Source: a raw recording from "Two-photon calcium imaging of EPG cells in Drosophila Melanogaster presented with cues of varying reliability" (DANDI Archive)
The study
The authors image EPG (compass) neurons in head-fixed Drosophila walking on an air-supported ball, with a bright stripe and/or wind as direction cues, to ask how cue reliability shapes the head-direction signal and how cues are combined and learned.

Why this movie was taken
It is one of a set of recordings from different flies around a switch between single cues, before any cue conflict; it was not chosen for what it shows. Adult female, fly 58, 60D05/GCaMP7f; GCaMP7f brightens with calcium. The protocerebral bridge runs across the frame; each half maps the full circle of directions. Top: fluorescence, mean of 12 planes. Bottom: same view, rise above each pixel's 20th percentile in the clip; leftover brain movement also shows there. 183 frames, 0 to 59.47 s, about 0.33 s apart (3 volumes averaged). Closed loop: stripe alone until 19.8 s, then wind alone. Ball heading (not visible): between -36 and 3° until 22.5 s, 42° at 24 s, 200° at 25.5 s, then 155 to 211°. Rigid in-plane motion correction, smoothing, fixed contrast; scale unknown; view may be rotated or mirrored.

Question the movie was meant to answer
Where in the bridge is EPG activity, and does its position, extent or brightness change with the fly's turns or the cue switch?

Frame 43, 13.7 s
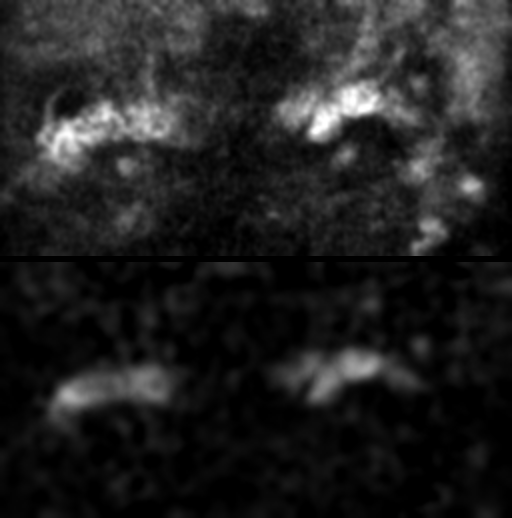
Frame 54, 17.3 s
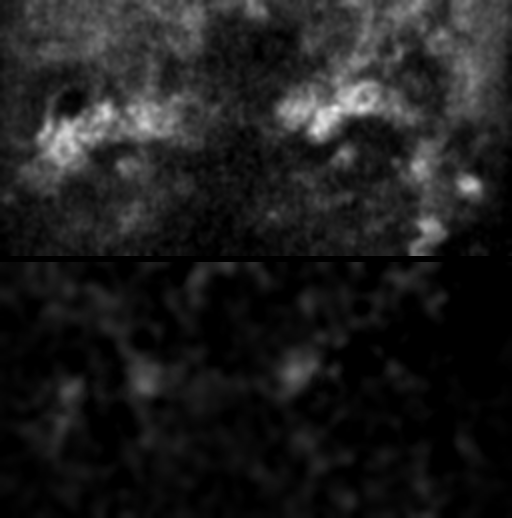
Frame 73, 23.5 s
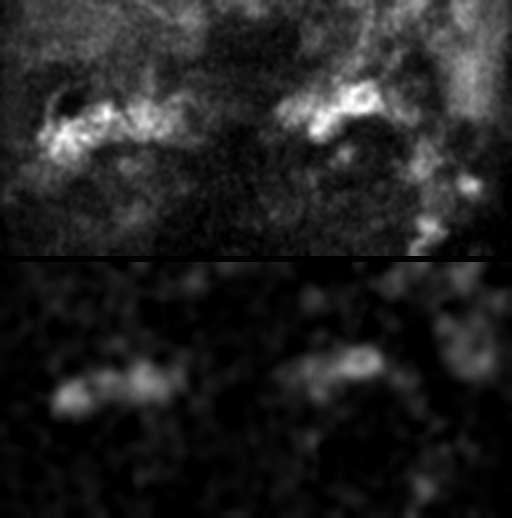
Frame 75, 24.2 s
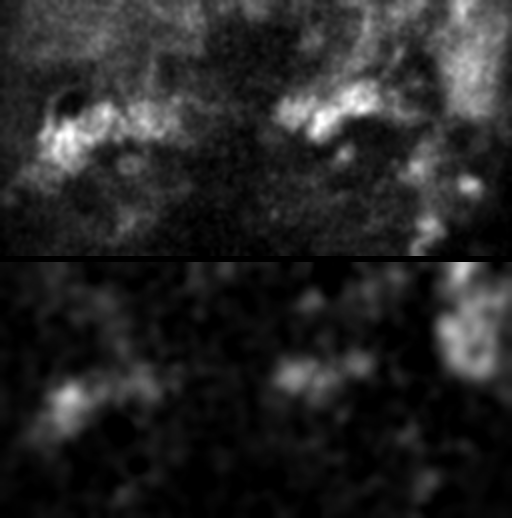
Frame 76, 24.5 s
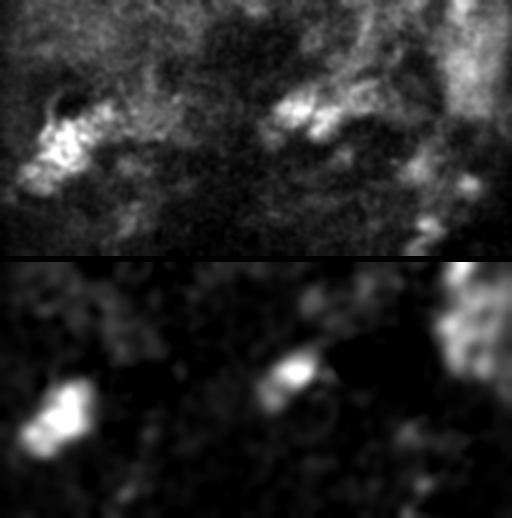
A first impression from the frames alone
Two restarts from near silence share almost the same broad pattern despite different cues and headings about 230° apart. Seen: after each quiet period calcium returns broadly, from lateral to medial in the half without bright spots. In the other half it covers the innermost glomeruli, a lower medial lobe and a mid-arch peak. The 51.0 s pattern closely resembles 13.7-15.0 s. One restart is under the stripe and one under wind. Inference: a silent ring may restart from a fixed, cell-intrinsic or wiring-biased template rather than from stored heading or the current cue. Uneven GCaMP expression could produce the same template if all EPG cells were driven equally.

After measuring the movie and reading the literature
Fly compass twice fades and returns alike
One fly's compass signal faded twice while the fly's heading was steady and came back in nearly the same pattern, but that pattern also occurs without any fading and resembles where the signal was before each pause, so a built-in restart pattern is not needed.

What this clip cannot settle comes first. A stored-position account needs restarts to fall closer to the earlier bump position than chance. Across 7 strict silences in 5 flies they do so only as a trend (53 against 76 degrees, p = 0.06; from the quiet period itself p = 0.21). In fly 58 the two returns are no closer than ordinary bump movement over the same time. A template account needs many restarts from different places in one fly, and this fly gives two.

The observation holds in 2 of 2 restarts. Compass activity fades to near zero at 8.5-12 s and to a dim level at 46-49.5 s, then returns with nearly the same profile: r = 0.97 after each position is scaled to its own range, and 0.89 after regressing out baseline fluorescence and variance. The far ends stay dark, so uneven expression with equal drive is unlikely. In-plane movement at the restarts is at most 0.5 px.

The template reading is not supported. The same profile appears in three epochs with no silence, at about 22.5, 35.3 and 40.5 s (r 0.90-0.97), so it is a broad bump position and not a signature of restarting. The bump was in similar places before both silences (profiles r = 0.89). The heading argument also fails: the bump-to-heading relation changed between the pauses, after the large turn and a later slide at nearly steady heading. The one other fly with two strict silences, fly 52, restarts at places 50 degrees apart.

The most likely explanation, at about 60%, is a bump that dims and returns near its earlier place. It rests mostly on published work: a bump that fades in a stationary fly typically reappears at the same location (Seelig and Jayaraman 2015, as summarised in PMC5306390), and the source paper calls the bump stable when the fly is not moving. Fly 54's strict event fits closely (19 degrees); fly 56 and one fly 52 event do not (95 and 102 degrees). A preferred zone of this fly's ring (20%) remains open.

Processing matters. Averaging 12 planes and 3 volumes can broaden the bump and hide the order of the first second. The percentile baseline and my scaling erase any bump kept in the first silence. The excerpt is about a minute of a far longer session (549 of 33053 volumes), so two like restarts may be a sampling accident. None of these would create the return itself, which is visible in the plain fluorescence. Forward speed is not given, so immobility is inferred from constant heading.

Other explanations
(a) Fixed wiring or cell-intrinsic template at restart (about 10%). For: r = 0.97 between 2 of 2 restarts. Against: same profile in 3 epochs without silence; fly 52's two strict restarts 50 deg apart. Not excluded for fly 58: n = 2. The needed test, many restarts in this fly from different starting places, cannot be run here.
(b) A preferred zone of this fly's ring, with or without silence (about 20%). For: both slides end near 105-130 deg, both returns at 161, and half of active frames lie within 36-43 deg of that site. Against: the bump also stays near -145 to -160 deg at 28-34 s and jumps to 58 deg at 24.6-26.5 s.
(c) Coincidence (about 10%). Two uniform positions fall within 20 deg about 11% of the time (inference), and given (b) more often.
(d) Uneven expression with equal drive: unlikely; resemblance survives scaling and regression (0.97, 0.89) and end ROIs stay dark.
(e) Movement or display: in-plane shift at restarts at most 0.5 px and the rise is in the top panel; unlikely, out-of-plane movement untested.

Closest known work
Nearest opened: PMC5306390 (by keyword), which summarises Seelig and Jayaraman 2015: in a long-stationary fly the bump would sometimes fade but typically reappeared in the same location when the fly resumed moving. Same phenomenon; ellipsoid body rather than bridge, and no comparison of two restarts across an offset change. Left as new: only that two restarts in one fly look alike at different headings. The 2015 paper (PMC4704792) is not in the open collection.
PMC9477501 (opened by keyword): representation persists in a fly standing still in darkness; no restart profile.
PMC12321575 (opened by keyword): source, as above.
PMC5440168 (opened by keyword): amplitude shifts higher when flies become more active; may explain dimming, not site.
PMC9729112, PMC8425968: seen in search only.

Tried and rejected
Expression template: unlikely. In-plane motion: rejected. Reading the stored bump inside the first silence: impossible, these frames define the floor; its quiet-restart r of -0.78 is noise-level signal at amplitude 0.05.
A first storage test on 9 events gave p = 0.002 and 0.014, but two were fly 54 episodes with amplitude hovering at threshold (0.29) and no clear restart; without them p = 0.06 and 0.21, and I use these.
My earlier use of fly 54 as a three-restart refutation is narrowed: two of its rises follow dim periods (amplitude 0.31, 0.34), not silences. Fly 56's 57 s event was no silence (0.53).
Hand-picked windows and automatic events give different distances (fly 58: 44 and 29, against 51 and 35 deg; fly 52's second event 159 against 102 deg), so angles carry tens of degrees of uncertainty.
Left and right arches differ by about 45 deg in nominal angle, so absolute angles depend on ROI placement.

